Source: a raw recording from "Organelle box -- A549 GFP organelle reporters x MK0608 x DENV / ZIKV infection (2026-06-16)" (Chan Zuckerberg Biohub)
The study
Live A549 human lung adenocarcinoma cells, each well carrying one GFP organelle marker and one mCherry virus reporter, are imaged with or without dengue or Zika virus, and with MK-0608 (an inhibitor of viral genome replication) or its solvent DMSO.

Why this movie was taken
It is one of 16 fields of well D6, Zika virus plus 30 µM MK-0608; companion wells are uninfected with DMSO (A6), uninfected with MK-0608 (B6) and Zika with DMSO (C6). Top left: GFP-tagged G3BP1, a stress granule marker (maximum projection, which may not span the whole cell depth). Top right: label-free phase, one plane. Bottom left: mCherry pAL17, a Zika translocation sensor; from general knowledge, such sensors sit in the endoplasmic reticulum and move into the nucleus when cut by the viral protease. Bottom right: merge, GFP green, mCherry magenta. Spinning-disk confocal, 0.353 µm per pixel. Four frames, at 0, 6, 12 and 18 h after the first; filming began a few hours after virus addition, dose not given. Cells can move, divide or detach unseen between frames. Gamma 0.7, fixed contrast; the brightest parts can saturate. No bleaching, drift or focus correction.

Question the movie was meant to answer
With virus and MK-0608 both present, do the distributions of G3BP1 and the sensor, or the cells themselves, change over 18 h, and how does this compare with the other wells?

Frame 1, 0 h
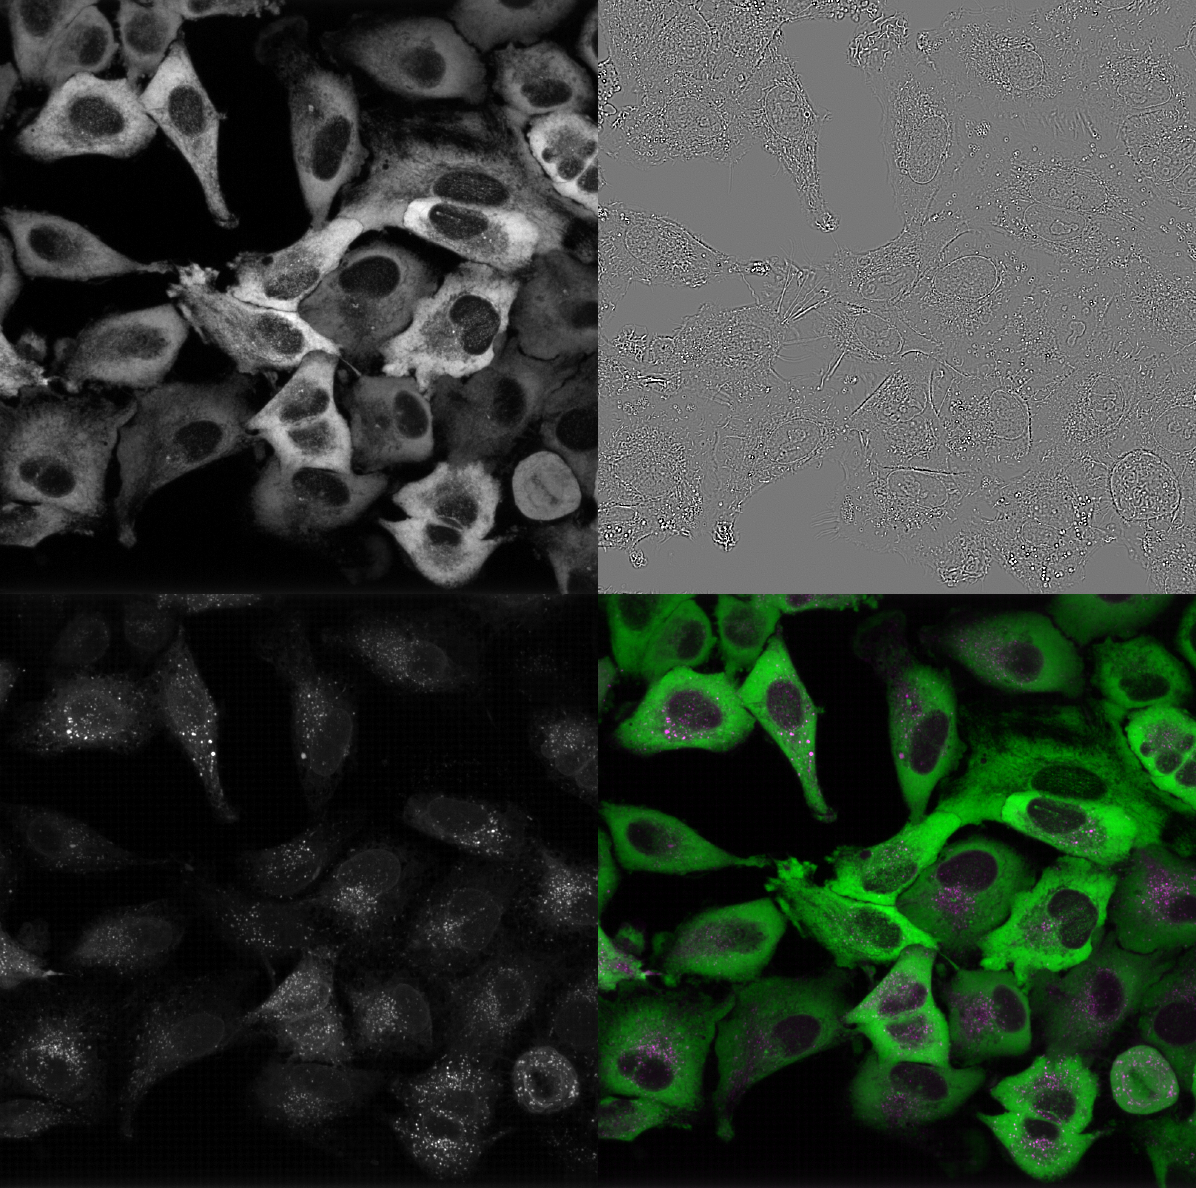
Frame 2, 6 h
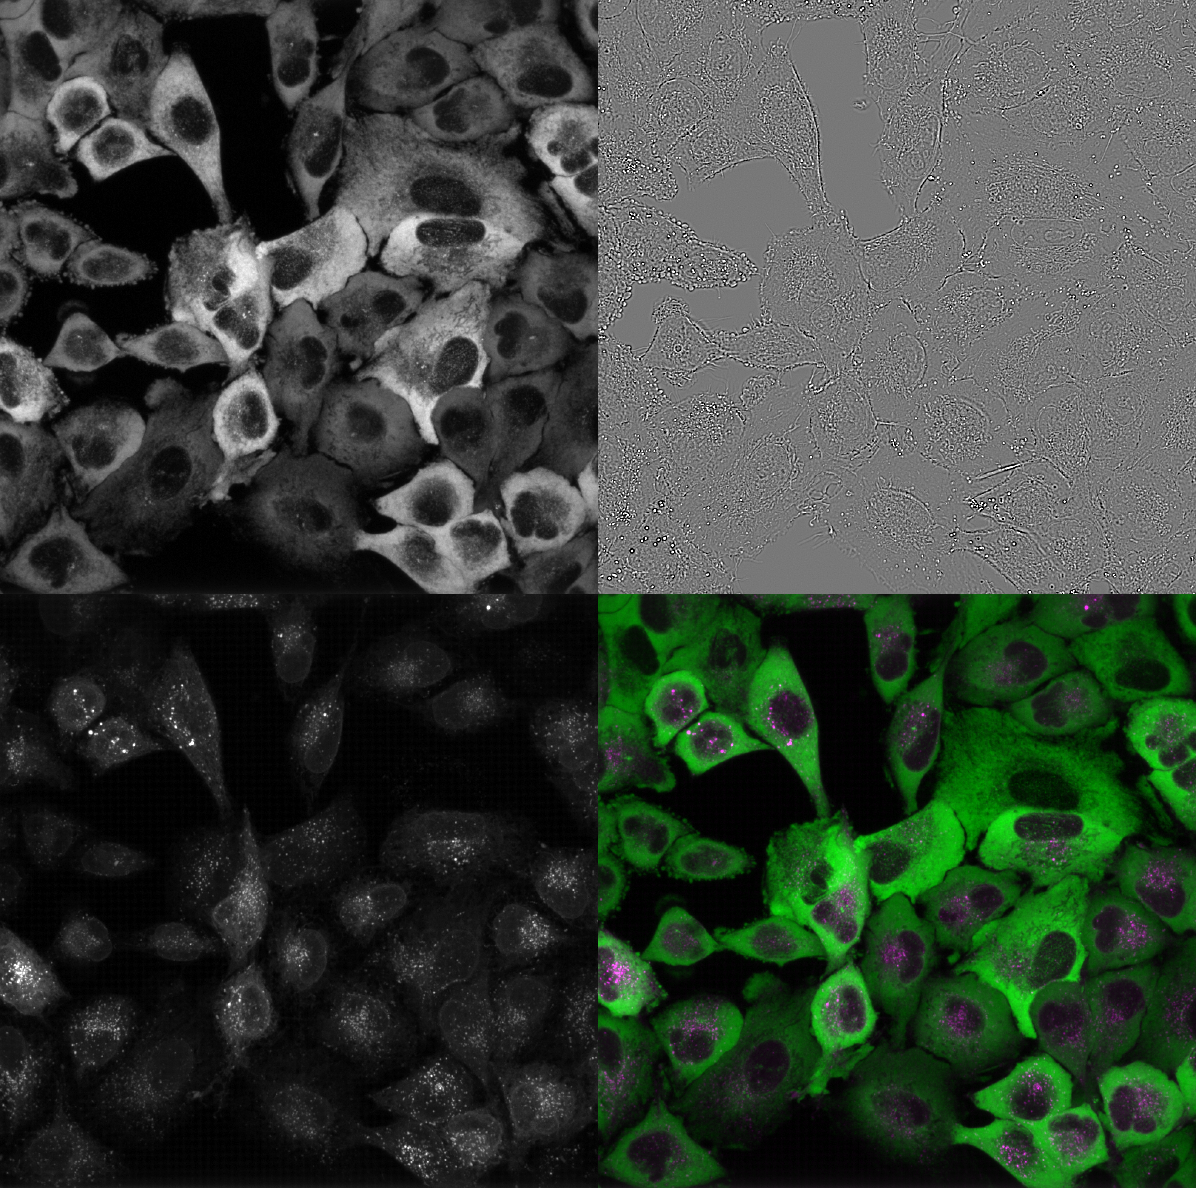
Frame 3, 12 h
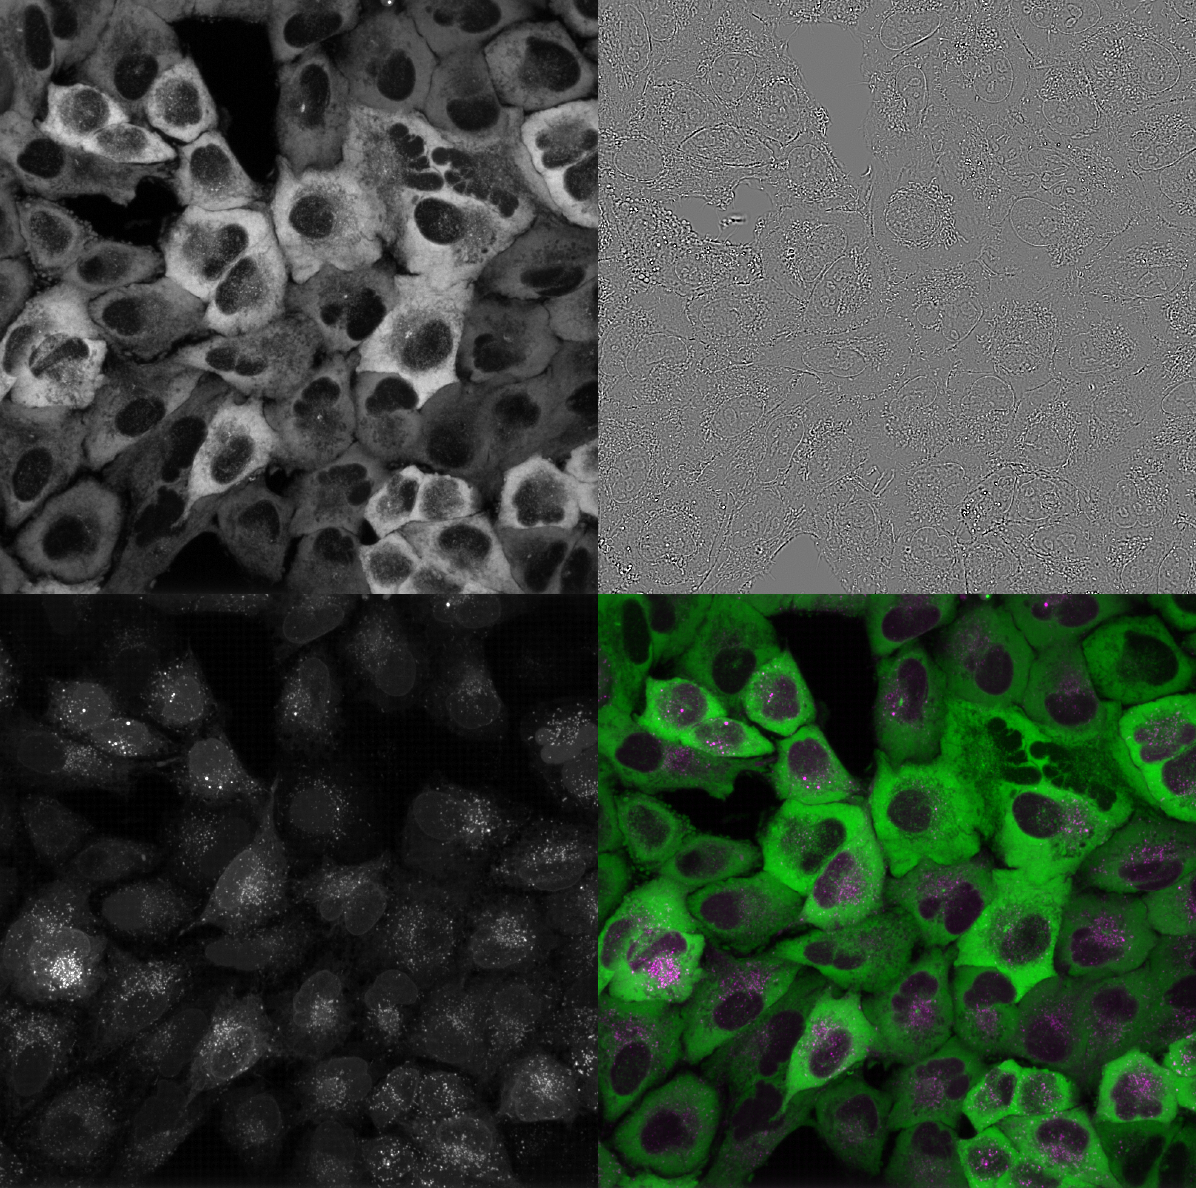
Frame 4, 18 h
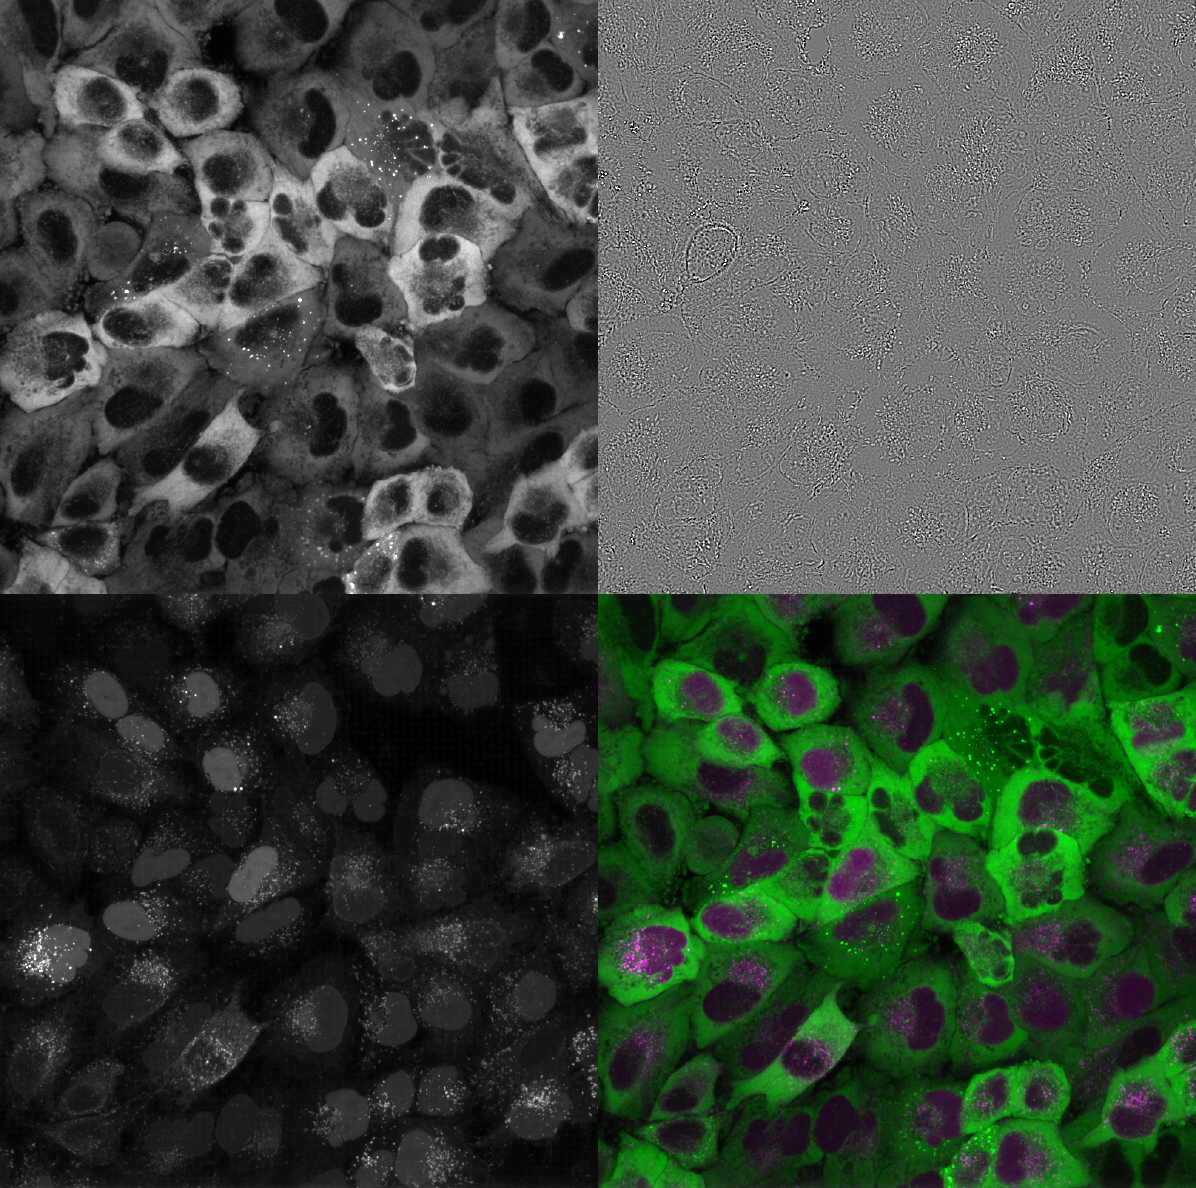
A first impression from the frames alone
G3BP1 granules form mainly in cells with little diffuse G3BP1, while most high-G3BP1 neighbours stay diffuse. Seen: at 18 h most granule cells (centre, centre-left, the left daughter of the flat cell, a lower-right cell) have dim diffuse G3BP1. Most of the bright cells touching them have none; one brighter cell at the lower edge is an exception. Established: raising G3BP1 usually promotes condensation, so the opposite bias is unexpected. Inference: granules may deplete the soluble pool, RNase L may destroy reporter mRNA and dim the cell, or dim cells may differ in infection or sensing. Many cells were already dim at 12 h, so low expression may precede the granules.

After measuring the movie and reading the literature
Granules form in both dim and bright cells
In this field most cells with G3BP1 granules look dim to middling, but across three fields of the same well granules form at every G3BP1 level, whereas without the inhibitor granule-bearing cells do lean dim once granules are present, for reasons not tested.

First, what counts against the finding. Granule-bearing places in three D6 fields at 18 h spread evenly over diffuse G3BP1 levels: 9, 10 and 9 of 28 clusters in the low, middle and high thirds, or 3, 8 and 7 of 18 at a stricter threshold. The same places 6 h earlier gave 6, 6, 6 of 18, and 11 hand-tracked D6 cells gave 5, 2, 4. Granule frequency independent of the 12 h level was the reader's own refutation, and within these small numbers it is met.

What is right: in this field about seven cells gain small round granules between 12 and 18 h, and most are dim to middling beside very bright diffuse neighbours. Of four followed back, three were already dim at 12 h. One of six automatic clusters is bright, matching the reader's lower-edge exception.

What speaks for a wider effect: in the infected well without inhibitor, granule clusters do lean dim (25, 16, 9 of 50 at 18 h, p 0.017; 24, 19, 9 of 52 at the strict threshold, p 0.018). They were not dim at the same place 6 h before (4, 7, 9 of 20), and fell more than rank-matched granule-free places (p 0.011), but this vanishes at the strict threshold (p 0.63). Clusters are not independent and this is two fields of one well.

Single cells agree only weakly. All 7 granule cells that began bright fell, but 12 bright controls overlapped (p 0.056), and all cells together showed no difference (0.91 against 0.93, p 0.28); mean signal including granules was kept (1.02 against 0.93). In D6_13 four similarly bright neighbours split, two granular and two not, with nuclear sensor in all; yet a rim measure fell as much in one control as in a granule cell.

Could the images make this? A maximum projection does not measure total protein; cell thickness, bright neighbours and granule visibility on dark cytoplasm all bias apparent dimness. Saturation is below 0.5 %. Six-hour gaps make tracks uncertain.

Untested: cause, granule identity, infection of individual cells. Small round foci recall RNase L-dependent bodies in A549 cells (PMC7008361; PMC13426940), an analogy only. The record reports no result, and the searches found no paper on G3BP1 level and granule choice in Zika infection. Verdict: fair local description, unsupported for well D6; low interest.

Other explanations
1. Low G3BP1 beforehand favours granules (about 15 %). For: 9 of 19 tracked cells in the lowest third; three of four in the main field. Against: 7 of 19 in the top third; no bias in a check. Small n; a modest bias is not excluded.
2. Granules deplete the diffuse pool (about 40 % as a partial contributor, C6 and bright cells). For: C6 lean, 7 of 7 bright granule cells fell, mean including granules kept (1.02), granule excess 10-13 % of projected signal in 3 cells. Against: p 0.28 over all cells, p 0.056 in bright ones, null at the strict threshold; no D6 effect; in the D6_13 quartet a rim measure fell as much in control C (0.59 to 0.46) as in granule cell A (0.50 to 0.40).
3. RNase L or translation shutoff lowers the reporter (about 15 %). For: small round granules, C6 dimness. Against: mean including granules did not fall. No RNA, PABPC1 or protein readout.
4. Differences in infection or sensing choose the responding cells (about 60 %, compatible with the main reading). Untested; nuclear sensor is also common in granule-free cells.
5. Display or projection alone (about 10 %): granules stand out more on dim cytoplasm, but bright granule cells are plainly visible.

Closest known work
Nearest: PMC7008361 (opened in passages): dsRNA makes A549 cells form small spherical G3BP1 foci through RNase L, distinct from stress granules. Same: cell type, small round foci. Differs: poly(I:C); passages read do not relate foci to a cell's G3BP1 level. 
PMC13426940 (opened in passages): adenovirus mutants give SGs or small spherical RLBs in a fraction of A549 cells. Differs: virus, fixed cells.
PMC6613768 (opened in passages): Zika blocks arsenite granules; modest G3BP1 fall by blot in Huh7. Differs: population blots, no single-cell tracking.
PMC8177694 (opened in passages): RNase L response varies between cells. Differs: not about G3BP1.
PMC9640912 (abstract only): live protease-cleaved ER reporter in dengue.
Left as new: only the weak single-well C6 association of granules with dim diffuse G3BP1, cause untested.

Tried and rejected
Low-threshold spot detection: 88-143 'spots' per frame in granule-free fields. Point patches: fell on nuclei, edges or background (notably cells 7b, 14_95); their nucleus/cytoplasm ratios were inconsistent and unused. Rim measure in the four-cell cluster: depends on disc size and did not favour granule cells. Loose-threshold clusters include false ones (4 at 0 h in the main field), so the strict threshold is reported beside it. The same-place test drops places near gaps (28 to 18 clusters in D6, 42 to 20 in C6) and ignores movement; granule-free places correlate only 0.48-0.63 over 6 h. Hand controls lean bright; tracks are by position and nuclear shape. Many tests, no correction. Not possible here: endogenous G3BP1 staining, total protein, short intervals, all 16 fields.

